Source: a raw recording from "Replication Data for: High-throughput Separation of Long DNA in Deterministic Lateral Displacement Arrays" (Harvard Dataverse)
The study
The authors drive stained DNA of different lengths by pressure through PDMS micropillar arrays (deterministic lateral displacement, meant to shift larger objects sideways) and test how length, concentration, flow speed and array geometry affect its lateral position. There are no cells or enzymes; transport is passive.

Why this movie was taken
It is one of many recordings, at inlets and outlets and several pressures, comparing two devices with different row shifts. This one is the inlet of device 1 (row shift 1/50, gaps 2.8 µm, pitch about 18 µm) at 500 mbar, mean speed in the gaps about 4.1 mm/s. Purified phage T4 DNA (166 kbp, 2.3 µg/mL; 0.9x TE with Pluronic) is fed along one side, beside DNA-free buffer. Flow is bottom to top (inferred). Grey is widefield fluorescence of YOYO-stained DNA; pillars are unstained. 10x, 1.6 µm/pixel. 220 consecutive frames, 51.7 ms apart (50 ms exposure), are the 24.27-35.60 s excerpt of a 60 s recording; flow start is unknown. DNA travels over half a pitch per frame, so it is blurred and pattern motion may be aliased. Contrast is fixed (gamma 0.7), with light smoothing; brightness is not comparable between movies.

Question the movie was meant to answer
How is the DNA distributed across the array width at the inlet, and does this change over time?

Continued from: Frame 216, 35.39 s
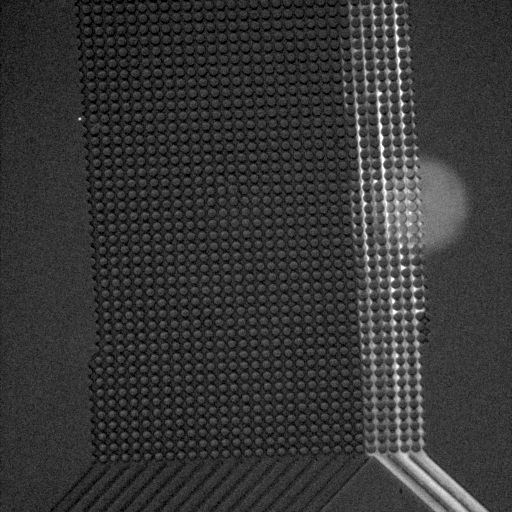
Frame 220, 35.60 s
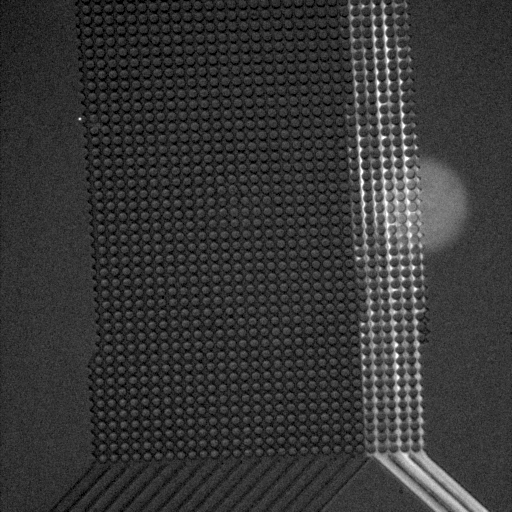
The T4 DNA finishes another replacement cycle. The strand just inside the buffer border runs out downstream, its tail passing the later rows by 35.55 s, and the mid-band strand leaves too. Behind them, DNA strengthens in the deeper lanes where bridges had appeared, supporting last note's guess that a new round was starting there.

A stub then forms just inside the border. Its front advances about three to four rows per frame at first, then five to six in the last frame, leaving a dense strand some eight rows long. This slow-then-fast travel needs no local holding: stretches in the first half of the array generally move more slowly than those farther on, perhaps because DNA shifts toward the faster liquid as it forms narrow strands. Some bridges do stay at one pillar for two frames while strands pass, so a little DNA may be briefly held, or repeatedly diverted, in the slow liquid between pillars. The hook at the wall step dims.

Over these 11 seconds, the feeds and border have held within about a lane: the inlet position is stable, while the internal distribution fluctuates without visible trend, probably through elastic instability, which this movie cannot prove.

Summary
Pressure drives stained T4 DNA and DNA-free buffer side by side through a tilted pillar array. Large objects should be bumped along the pillar lines, but millimetre-per-second flow probably stretches these soft coils faster than they relax.

Throughout 24.27-35.60 s, DNA occupies five strong lanes and a weak edge lane at entry. One lane is added about ten rows in, where both array walls step by one pitch, so the band does not spread. Its border with buffer follows one pillar line and holds within about a lane. The lane just inside the border keeps its average strength over all 41 visible rows, although liquid following the mean flow should have moved about 0.8 lane away by then, so most T4 there appears to be bumped. The weak edge lane loses nearly half its DNA.

Farther in, DNA repeatedly gathers into dense strands and thins again. Lane strength varies by about 10% in the first rows and 20-35% beyond row 30. These stretches move downstream at about 1.3-1.6 mm/s in the first half of the view and 1.7-2.2 mm/s later, close to the liquid's expected average of about 1.4-1.5 mm/s along a lane, and gain strength on the way. Between frames only one shift matches the pattern, and no part of it stays fixed, so aliasing is unlikely. Elastic stress in stretched DNA is the leading explanation, though neither flow nor stress was measured.

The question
The movie answers the question clearly for the band's position and partly for its internal distribution. DNA enters on the sample side only, and most buffer lanes stay dark. The frames at 24.27, 29.44, 32.86, 34.41 and 35.60 s show the same fairly even entry and nearly the same border. A fixed unevenness between lanes is already present at entry and persists downstream. On top of it, lane strength changes continually without visible trend. The outermost lane fills and empties: it is strong downstream at 24.27 s and nearly empty over about nine rows at 29.44 s.

A single frame downstream therefore cannot represent the distribution; averaging is needed. The movie does not cover flow start, absolute DNA amounts (exposure and optical glow interfere) or what reaches the outlet.

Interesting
1. DNA bunches along the flow and does not simply trade places between lanes. Neighbouring lanes vary almost independently, and DNA summed across the band varies by about 13% downstream against 5% at entry, falling to about 60% of normal near 34.3 s. Strands of 14-18 rows (250-300 µm, about 90 µm of it blur) must hold many molecules, yet the feed is, by my estimate, several-fold below coil overlap; known DNA waves were seen at about 400 µg/mL (PMC10893274). I am confident of the bunching, less so of its cause. Vary DNA length, concentration, viscosity and pressure, add tracer beads, and image at 1 kHz.

2. Bright bridges between pillars last one or two frames at one site. On average the lane on their buffer side is about 6% richer upstream and 6% poorer downstream, and the lane on their sample side about 4% richer downstream. A little DNA may cross toward the sample side there, or be held and released as in the collecting and shedding reported in square arrays (PMC10893274). Confidence is moderate. Track sparse single molecules at 40x.

3. A bright hook, always present but varying, sits where the sample-side wall steps outward. DNA turns there into the added lane, whose first three cells stay DNA-free. The wall step is clear; whether that sharp turn stretches or breaks DNA is unknown. Check recovered DNA length and compare a smoother wall.

